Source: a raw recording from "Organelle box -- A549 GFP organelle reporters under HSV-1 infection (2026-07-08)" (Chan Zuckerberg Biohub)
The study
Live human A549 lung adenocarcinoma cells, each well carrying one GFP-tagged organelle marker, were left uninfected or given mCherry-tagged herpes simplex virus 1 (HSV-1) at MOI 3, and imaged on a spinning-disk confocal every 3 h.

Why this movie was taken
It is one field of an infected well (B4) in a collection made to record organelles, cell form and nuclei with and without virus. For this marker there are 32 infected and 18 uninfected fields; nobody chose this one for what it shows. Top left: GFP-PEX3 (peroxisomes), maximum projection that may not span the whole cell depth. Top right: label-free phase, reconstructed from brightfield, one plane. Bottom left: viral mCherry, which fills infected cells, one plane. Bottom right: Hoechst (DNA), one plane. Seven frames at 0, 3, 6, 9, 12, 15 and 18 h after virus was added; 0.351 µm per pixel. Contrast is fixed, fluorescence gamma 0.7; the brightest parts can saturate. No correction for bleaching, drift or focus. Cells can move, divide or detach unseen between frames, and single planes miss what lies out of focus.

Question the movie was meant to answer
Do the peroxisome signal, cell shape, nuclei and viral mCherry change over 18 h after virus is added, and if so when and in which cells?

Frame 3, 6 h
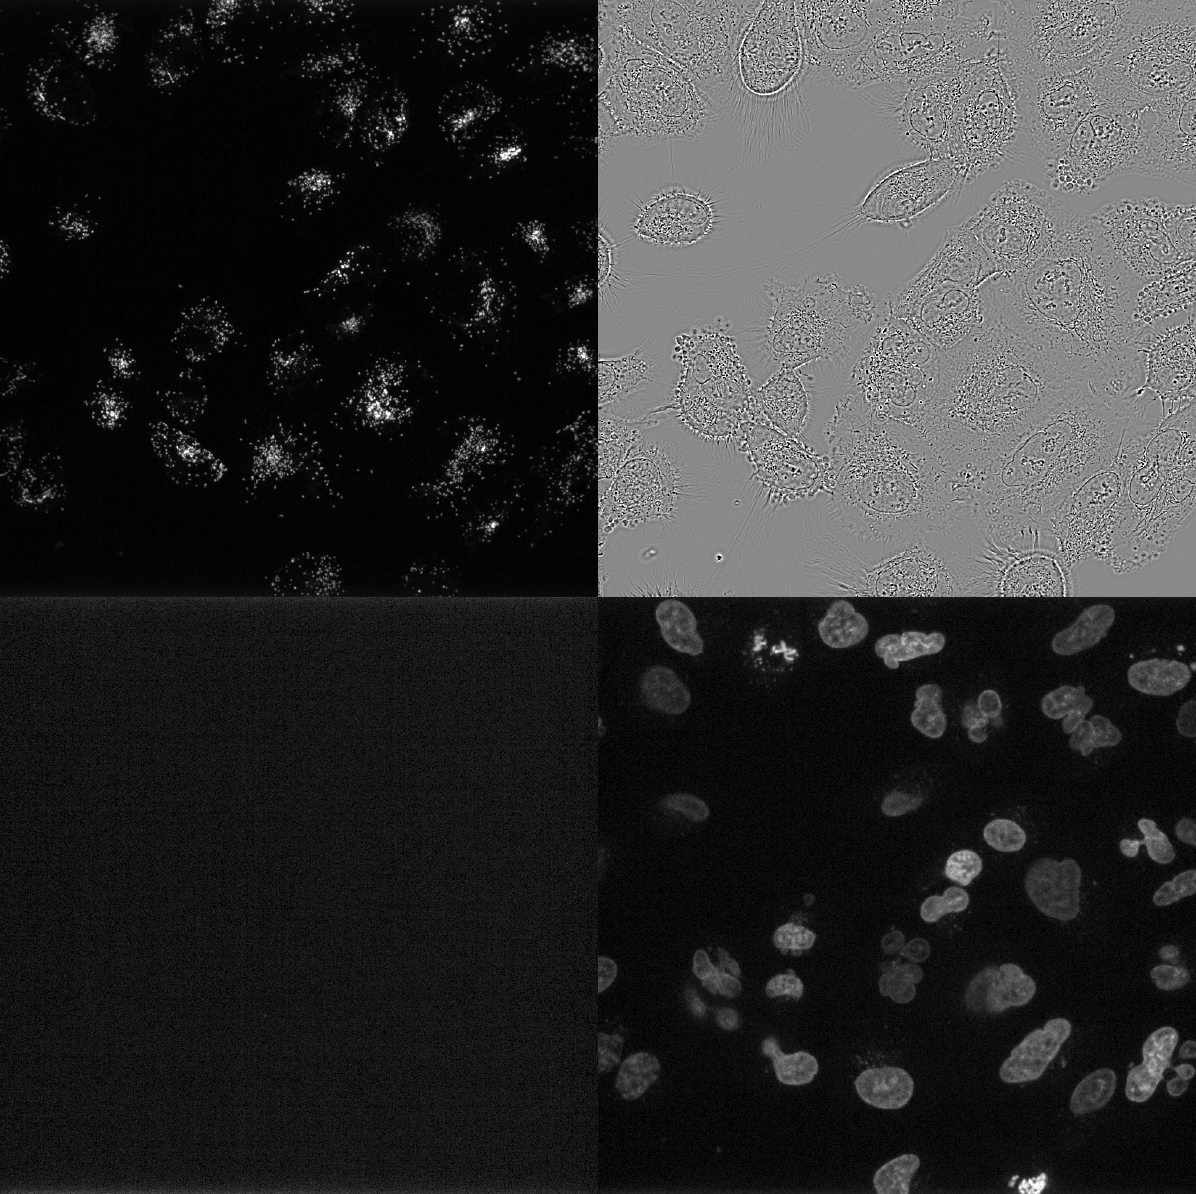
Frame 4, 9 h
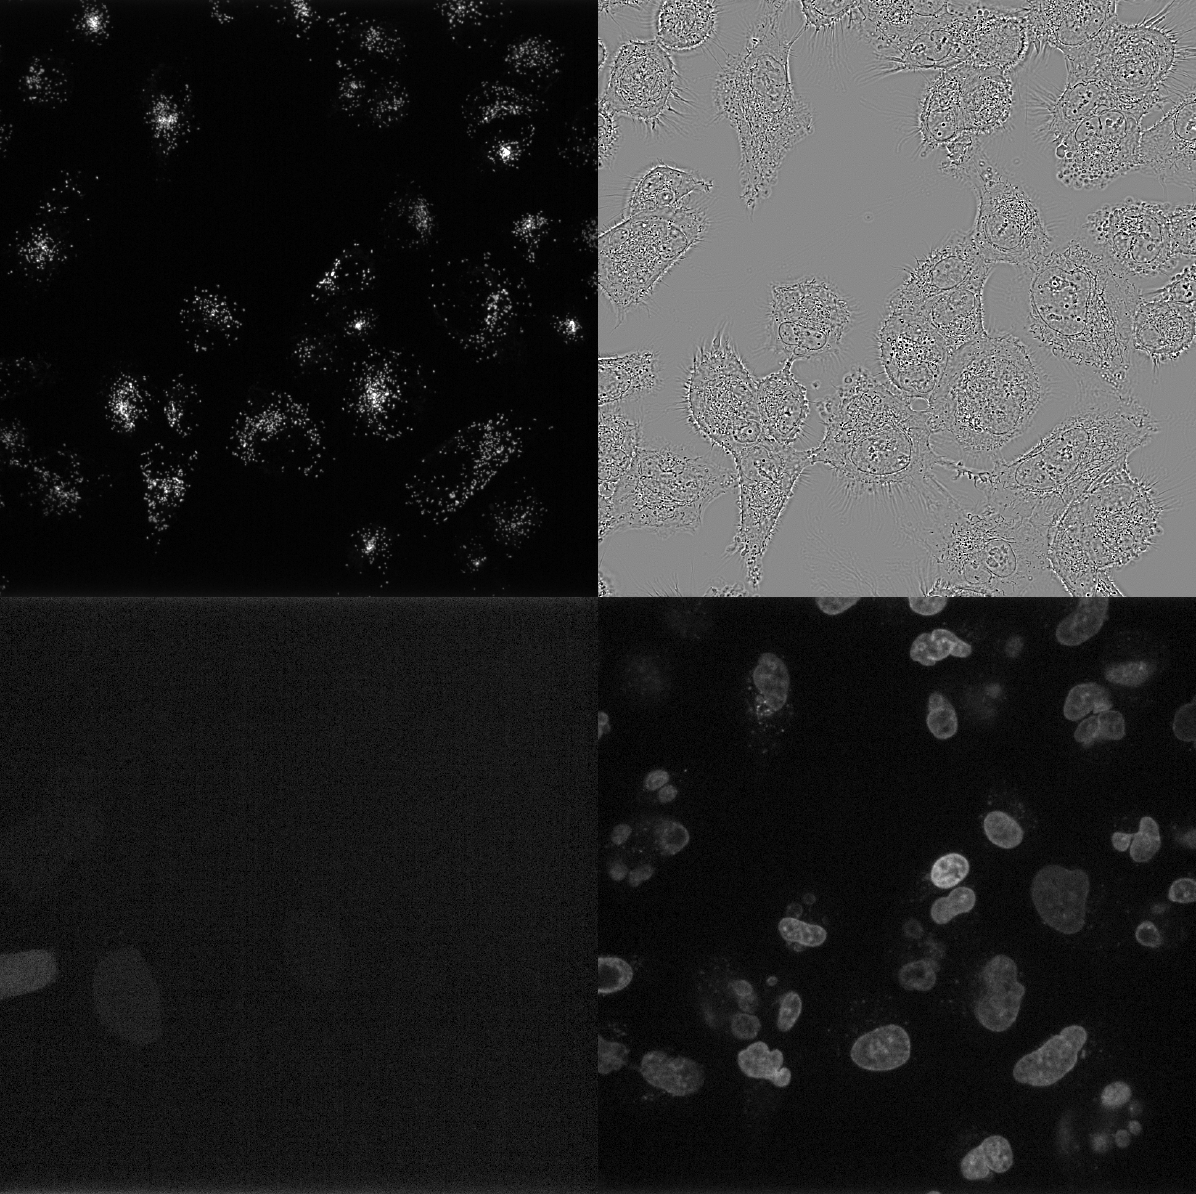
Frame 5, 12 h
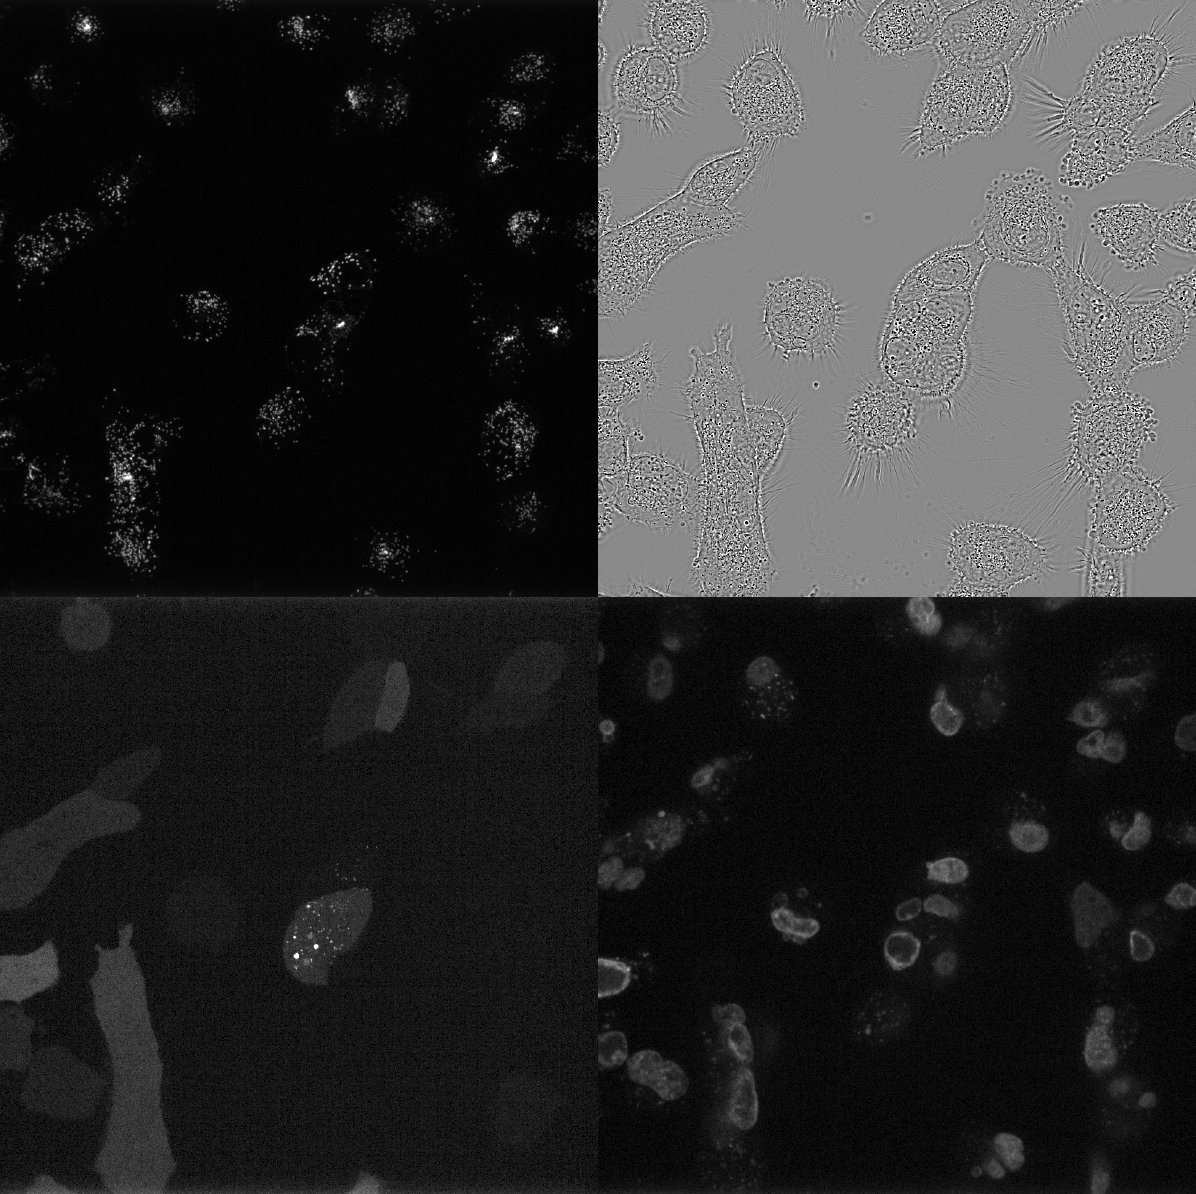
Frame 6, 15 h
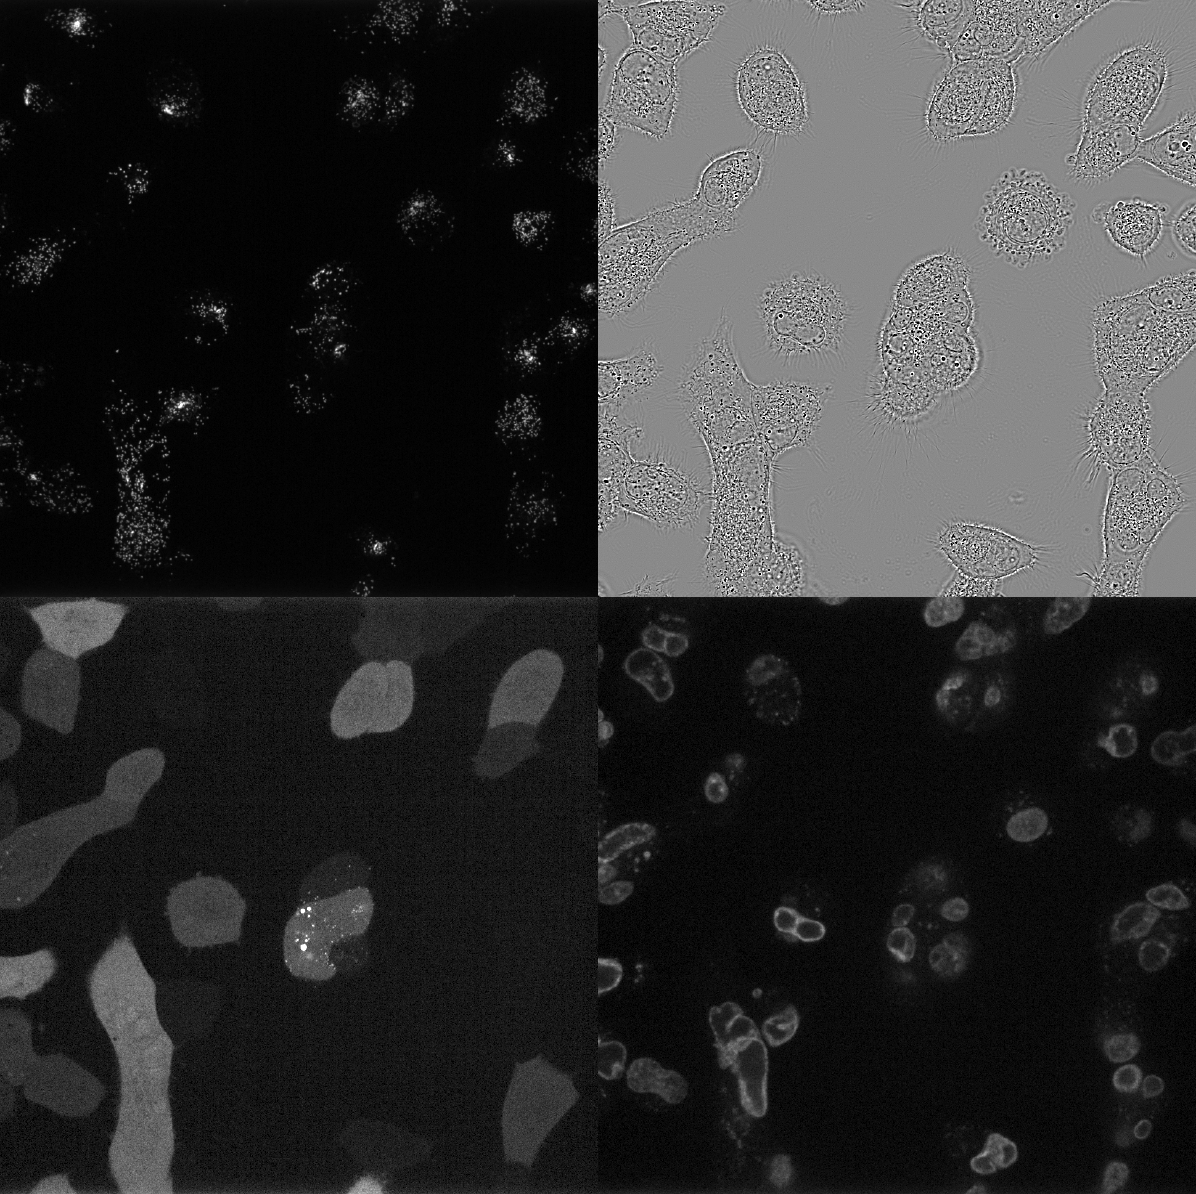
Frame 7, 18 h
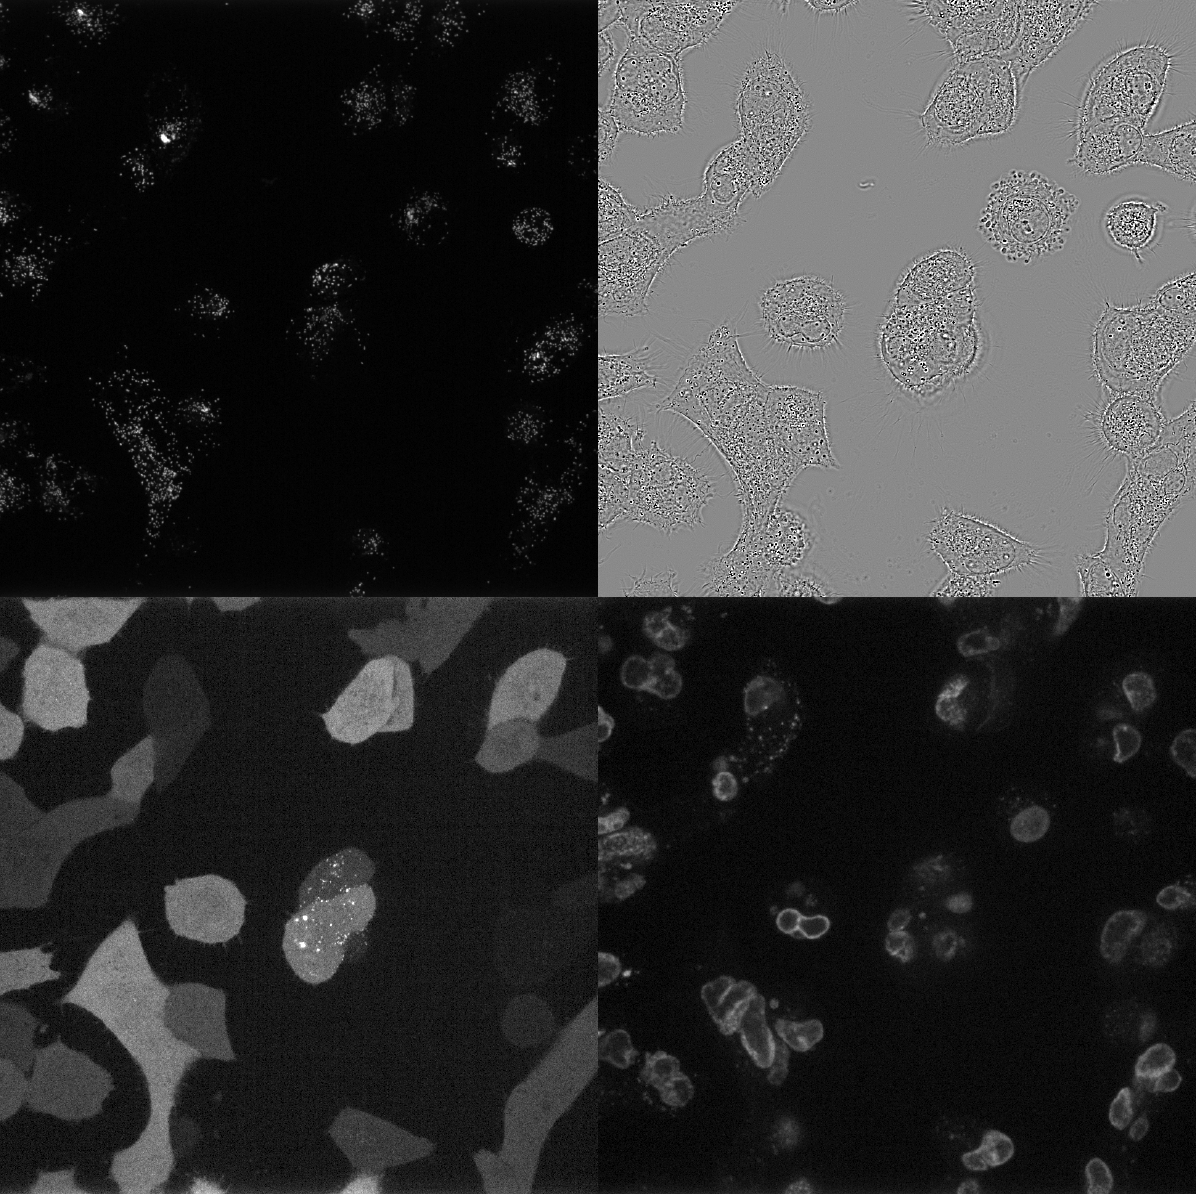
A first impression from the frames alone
A probable syncytium respreads and packs its nuclei while a touching infected neighbour stays separate. Seen: from 12 h a long body has even mCherry, several nuclei and dispersed peroxisomes. By 15–18 h its ring-like nuclei crowd together with flattened facing sides, and its top spreads while many other cells stay compact. Its right neighbour turns positive but keeps a sharp mCherry step. Established: extensive cell fusion is typical of syncytial HSV-1 variants and depends on cell type. Inference: fusion may be restricted to certain contacts or infection stages, and the fused body may regain adhesion or draw its nuclei together by microtubule motors. Overlapping cells are not excluded.

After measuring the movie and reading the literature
Infected cells may merge; touching neighbour stays separate
In one of four infected fields, between 9 and 12 hours after herpes virus was added, a faintly glowing lung cell and a dark cell touching it became one long body with near-even viral colour, possibly by fusing, while another touching cell kept a sharp boundary to the end of filming.

The decisive tests of fusion (a membrane between the nuclei in z-stacks, or dye exchange after bleaching) cannot be run on these movies. What follows is one body, the only clear case in four infected fields.

HSV-1 carries a membrane-fusion machine, yet infected cells usually stay single; changes in gB, gK, UL20 or UL24 let neighbours merge (PMC5962101). Is the long red column such a merger?

Looking back in time helps. At 9 h its upper half is a faintly positive oval cell and its lower half a separate triangular cell without mCherry (61 versus about 0). At 12 h both places belong to one body whose mCherry falls from 282 to 224, and it stays near-even at 15 and 18 h. Its area (1907 um2) is near that of both cells (1700), not the upper one (842). Summed peroxisome signal also equals the two cells' sum, but the field lost 36% meanwhile, so that match is partly luck. At 0-3 h the upper mass looks like two cells.

The right neighbour touches the body at 9-18 h, turns positive late (15, 52, 402) and keeps a step less than 1 pixel wide. Among automatically outlined touching regions, ratios below 0.8 were 18/19, 51/58 and 85/96 at 12, 15 and 18 h.

Several measurements go against fusion. Two other pairs in this field matched once and then diverged, and a pair in C_4_15 stayed within 7-12% for three frames with a border still visible. The column has local steps of 9-13%. At 15 h phase shows an arc crossing it, with mCherry 8% different; the arc is not seen at 18 h. It may be a nuclear outline or a remaining border. I put fusion at about 60% and matched apposed cells at about 33%.

The GFP projection could blend overlapping cells and so mimic mixed peroxisomes. mCherry and Hoechst are single planes: a thin membrane or stacked nuclei could be missed, but this does not create evenness. Gamma was undone; frames are 3 h apart.

The rest weakens. Ring-like nuclei crowd, but multilobed nuclei exist at 0 h and in uninfected wells. The top widens while the waist narrows, without gain in area. Viral cause, contact gating, motors and adhesion are untested.

No other infected movie opened showed a clear dark-to-even change (0 of 3). Uninfected fields lack mCherry.

There is no source paper. Syncytia and partner preference are known; one live A549 example is what is left. The archived 3D phase stacks are the next test.

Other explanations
1) Two or three tightly apposed unfused cells whose mCherry happens to match (about 33%). For: the 15 h arc; local steps; two other pairs in the same field matched once then diverged (279/335 to 258/505; 537/564 to 939/768); the C_4_15 pair stayed at ratio 0.88-0.93 for three frames with a border still visible. Chance: 12-14% of all within-field region pairs reach ratio >=0.8, and 1/19, 7/58, 11/96 touching pairs at 12, 15, 18 h (automatic, imperfect; fused cells count as one region there). Against: 61 versus 0 start; by 18 h nuclei interleave and peroxisomes run through.
2) The upper cell spread alone and the lower cell left or slid out of the field (about 5%). Against: area and second nucleus. A cell entering at the bottom at 15 h keeps this open.
3) One pre-existing multinucleate A549 cell. Against: two bodies with a step at 9 h. It explains part of the nuclear count.
4) Imaging. See full report: the GFP projection can merge overlapping cells, but it cannot make the single-plane mCherry even; mCherry is unsaturated in the body and neighbour steps are sharp in the same frames.

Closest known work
Nearest: PMC5962101 (opened by passages). Vero cells; states cell fusion rarely occurs in HSV-1 infection, that gB/gK/UL20/UL24 changes cause syncytia (UL20 and UL24 weakly), that gK-syn prefers infected partners and gB-syn fuses with uninfected neighbours. Same: partial fusion and partner preference. Differs: fixed Vero cells with salubrinal or syncytial mutants. Left as new: one live A549 example in which a dark cell becomes even with a positive one while a touching cell does not.
PMC12499918 (opened by passages): HSV-1 evolves to syncytial plaques in Vero culture, so a passaged stock could carry variants. Differs: Vero, plaque and population level.
PMC10535440 (opened by passages): UL24 nuclear-export mutation gives syncytial plaques (title); passages read concern fixed cells.
PMC13556964 (opened by passages): review of syncytial HSV-1; mechanism incompletely understood.
PMC10892784 (abstract only): hyperfusogenic ANG strain gB.
No result in these searches tracked reporter mixing between A549 cells.

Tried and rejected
Neighbour-ratio statistics as a fusion test: touching pairs match no more often than random pairs, and segmentation splits and merges some bodies, so it gives only a chance rate. Upper-left and top-centre bodies of the main movie as further fusions: rejected, mCherry diverged after one matching frame. GFP conservation as proof: rejected, because field-wide loss, hand outlines and overlap make the match partly luck. Total mCherry dilution from 9 to 12 h: not usable, expression rises too fast. 'Respreading' as gain of area: not found. Nuclear count as proof: rejected because of lobed nuclei at 0 h and in controls. Not done: GFP on either side of the 15 h arc; all contacts tracked by hand; adhesion recovery in the literature (search refused).

